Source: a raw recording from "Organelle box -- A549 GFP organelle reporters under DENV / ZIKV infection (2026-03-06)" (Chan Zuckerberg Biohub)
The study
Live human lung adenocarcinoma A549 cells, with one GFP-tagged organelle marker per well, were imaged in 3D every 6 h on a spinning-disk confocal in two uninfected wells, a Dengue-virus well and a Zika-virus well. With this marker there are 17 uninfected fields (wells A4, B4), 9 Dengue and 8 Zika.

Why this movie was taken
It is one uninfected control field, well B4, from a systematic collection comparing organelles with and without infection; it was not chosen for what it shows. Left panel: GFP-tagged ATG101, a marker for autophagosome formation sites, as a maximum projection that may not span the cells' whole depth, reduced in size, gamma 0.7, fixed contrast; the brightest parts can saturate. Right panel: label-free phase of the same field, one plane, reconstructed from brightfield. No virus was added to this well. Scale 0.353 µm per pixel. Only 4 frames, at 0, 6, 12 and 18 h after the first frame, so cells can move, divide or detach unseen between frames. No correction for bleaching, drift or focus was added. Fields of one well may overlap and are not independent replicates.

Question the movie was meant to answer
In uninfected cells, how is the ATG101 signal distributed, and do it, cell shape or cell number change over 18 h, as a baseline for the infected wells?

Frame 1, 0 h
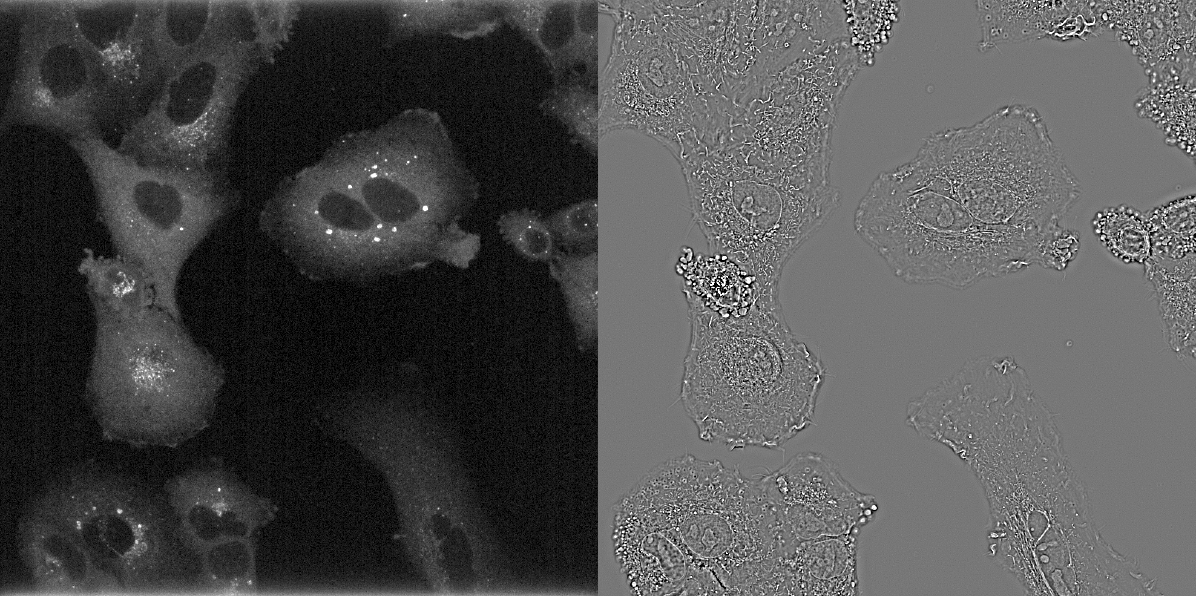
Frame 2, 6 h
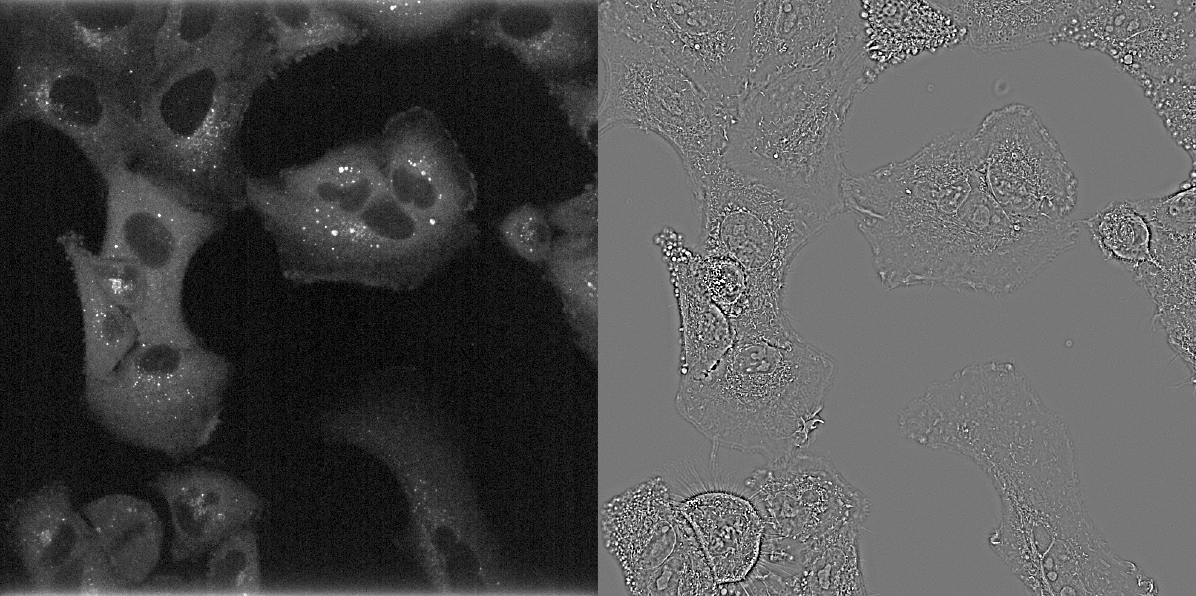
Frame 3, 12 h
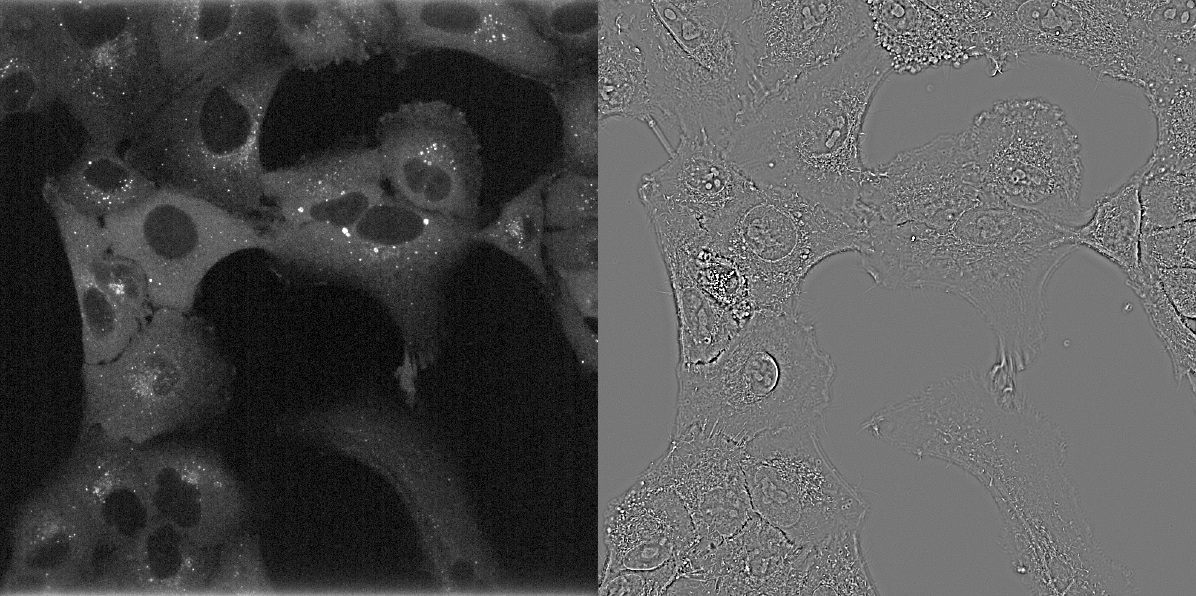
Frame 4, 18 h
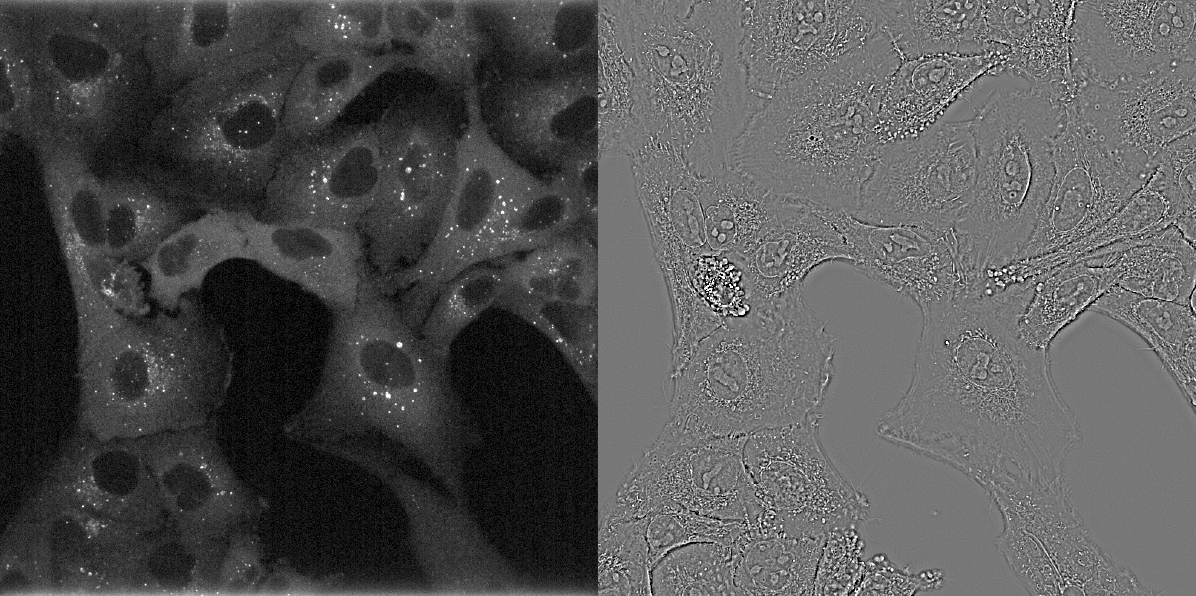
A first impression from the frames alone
A high-soluble, low-puncta ATG101 state lasts 12 h and appears in both probable daughters. The frames show an evenly bright cytoplasm with very few puncta at 0, 6 and 12 h, beside puncta-rich neighbours in the same medium. Both cells of the 18 h arch look the same, and their nuclear areas (about 120 and 150 µm²) sum to that of the earlier nucleus. Inference: the state is stable across interphase and passed on through division, so local nutrients alone do not set puncta number. The upper neighbour shows the opposite pattern, dimmer cytoplasm with a dense cluster, which suggests but does not prove an exchange between soluble and membrane-bound pools.

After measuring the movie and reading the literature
A hazy, few-spotted cell and its likely daughters
In one uninfected lung-cancer culture, one cell kept a bright, even haze of the autophagy protein ATG101 and fewer bright spots than most cells for 12 hours, and two similar cells, probably its daughters, stood in its place at 18 hours, but one family cannot show that a low spot number is inherited.

The test that inheritance needs, sister pairs against random pairs, could not be run: too few divisions can be followed at 6 h spacing. What follows concerns one presumed family.

ATG101 helps start autophagosomes and is partly dissolved, partly in spots. The first reader saw a cell with much haze and few spots, followed at 18 h by two alike. In 144 cell-time records from four uninfected movies, its haze lies at percentiles 94-98 and its spot density at 4-11 from 0 to 12 h; the 18 h cells lie at 81-88 and 3-13. Haze is the highest in its frame in 3 of 3 frames. Spots are fewest in only 1 of 3, at 12 h. Other detectors make 6 h and the right-hand daughter only mildly low, and the left-hand one holds faint small spots. Injected spots of typical brightness were recovered, faint ones often not. The depth limits of the projection and the reduced image could also hide faint spots.

The two cells are probably daughters. Their nuclei sum to 261 µm2 against 250 before, summed signal differs by 5% in hand outlines, and a seam lies between them. Division was not seen.

Haze is steady: rank correlation 0.93 over 6 h in 17 tracks. Daughters receiving their mother's protein should share it; inherited expression is known in other cells (PMC6418128). Spot density is less certain: rho 0.43, with an interval reaching zero (-0.04 to 0.73), though the punctate fraction persists better (0.64, 0.27 to 0.84). Nor are the two daughters unusually alike: 18 of 91 pairs in that frame are as close in density, and 6 of 91 are both as low. Chance is therefore a fair account. Timing is another: the count is lowest before the presumed division, and initiation spots are reported to fall in mitosis (PMC7138195). Two clearly rounded cells are spot-poor, but another is spot-rich, and nuclear size does not predict spots.

The suggested exchange between pools is not supported: haze and spots are unrelated, or weakly positive without this family. The upper neighbour has ordinary haze and is spot-rich only at 18 h.

Neighbours in one medium differ, so shared medium does not fix spot number; local nutrients were not measured. The record reports no such analysis. What remains is one family, cause untested, plus a hint that the punctate fraction is a slow cell property worth following through divisions at short intervals.

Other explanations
A. Cell-cycle lowering of puncta near division (contributing, about 40%). For: minimum at 12 h with the largest nucleus; two clearly rounded cells (main 6 h, uninfected1_3 0 h) are puncta-poor, with a third doubtful (uninfected1_7 6 h) (by eye); ATG13/WIPI2 work argues for repression in mitosis. Against: 0 h also lowish; one rounded cell (uninfected2_8 6 h) is puncta-rich; nuclear area does not predict puncta (rho 0.09).
B. Heritable low-initiation state (about 10%). For: both presumed daughters low; punctate fraction persists over 6 h (0.64, interval 0.27-0.84). Against: 1 family, 6 h ordinary by some detectors, right daughter mild, pair not unusually alike, density persistence interval includes zero.
C. Trade-off between soluble and membrane pools (about 5%): not supported. Haze vs density rho 0.11 (p 0.19), vs fraction 0.01; without the family 0.20 (p 0.02) and 0.08, positive, not negative. A sum-conserving exchange inside one cell over minutes is untested.
D. Haze masking as main cause (about 10%): injection rejects it for typical spots only.
E. Arch cells are immigrants (about 15%).
F. Some spots are autofluorescent or lysosomal: cannot be excluded without untagged cells.

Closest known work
Nearest opened: PMC6418128 (passages): mouse stem-cell reporters; transcriptional activity strongly correlated between sisters and transmitted mother to daughter. Same: inherited expression level, which would account for the haze. Differs: not ATG101, not puncta. It cites Sigal 2006 on protein-level memory, not opened.
PMC7138195 (opened, passages): autophagy initiation repressed in mitosis, argued from ATG13 and WIPI2 puncta. Same complex; differs: not interphase or lineage.
PMC7282624 (opened, passages): CDK1 phosphorylates ULK1-ATG13 in mitosis; no lineage counts in the passages read.
PMC5129964 (opened, passages): LC3 puncta fewer in mitosis, flux lower in late G2 and G1 than in S; not lineages.
PMC6039982 (abstract only): A549 pedigree correlations under toxin. PMC8143212 (abstract only): ATG13 puncta dynamics.
Left as new: only a single presumed family with low ATG101 puncta on both sides of a division, an anecdote.

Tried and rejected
Automatic nuclear segmentation missed the focal nuclei; discarded for hand seeds. The first persistence test (haze 0.90, density 0.48, fraction 0.65, 32 pairs) included a 12 h gap and ambiguous seeds; replaced by a check with 30 pairs. In it, density persistence at 5-sigma spots is 0.38 (interval -0.11 to 0.69); at stricter thresholds 0.53-0.54 with intervals above zero. Tracks were linked by hand by position, possibly helped by appearance, which would inflate persistence. Exchange: no trade-off. Nuclear size: no relation. Formal sister test: attempted by inspecting candidate divisions, not possible. In uninfected1_3 a smooth rounded cell is followed by one probable daughter with a dense puncta cluster nearby and one with few, by eye, which speaks against sister likeness.
PROJECTION AND DISPLAY: maximum projection over an unknown depth could miss puncta outside the slab, or merge stacked ones, and the reduced size and video compression blur faint ones, so absolute counts and mild differences could be so produced. It favours local bright points in every cell alike and does not readily explain highest haze in 3 of 3 frames, but differences in cell thickness could contribute to haze. Saturation caps bright spots, lowering fractions in puncta-rich cells, not in this one. Four frames cannot show what happened between them.

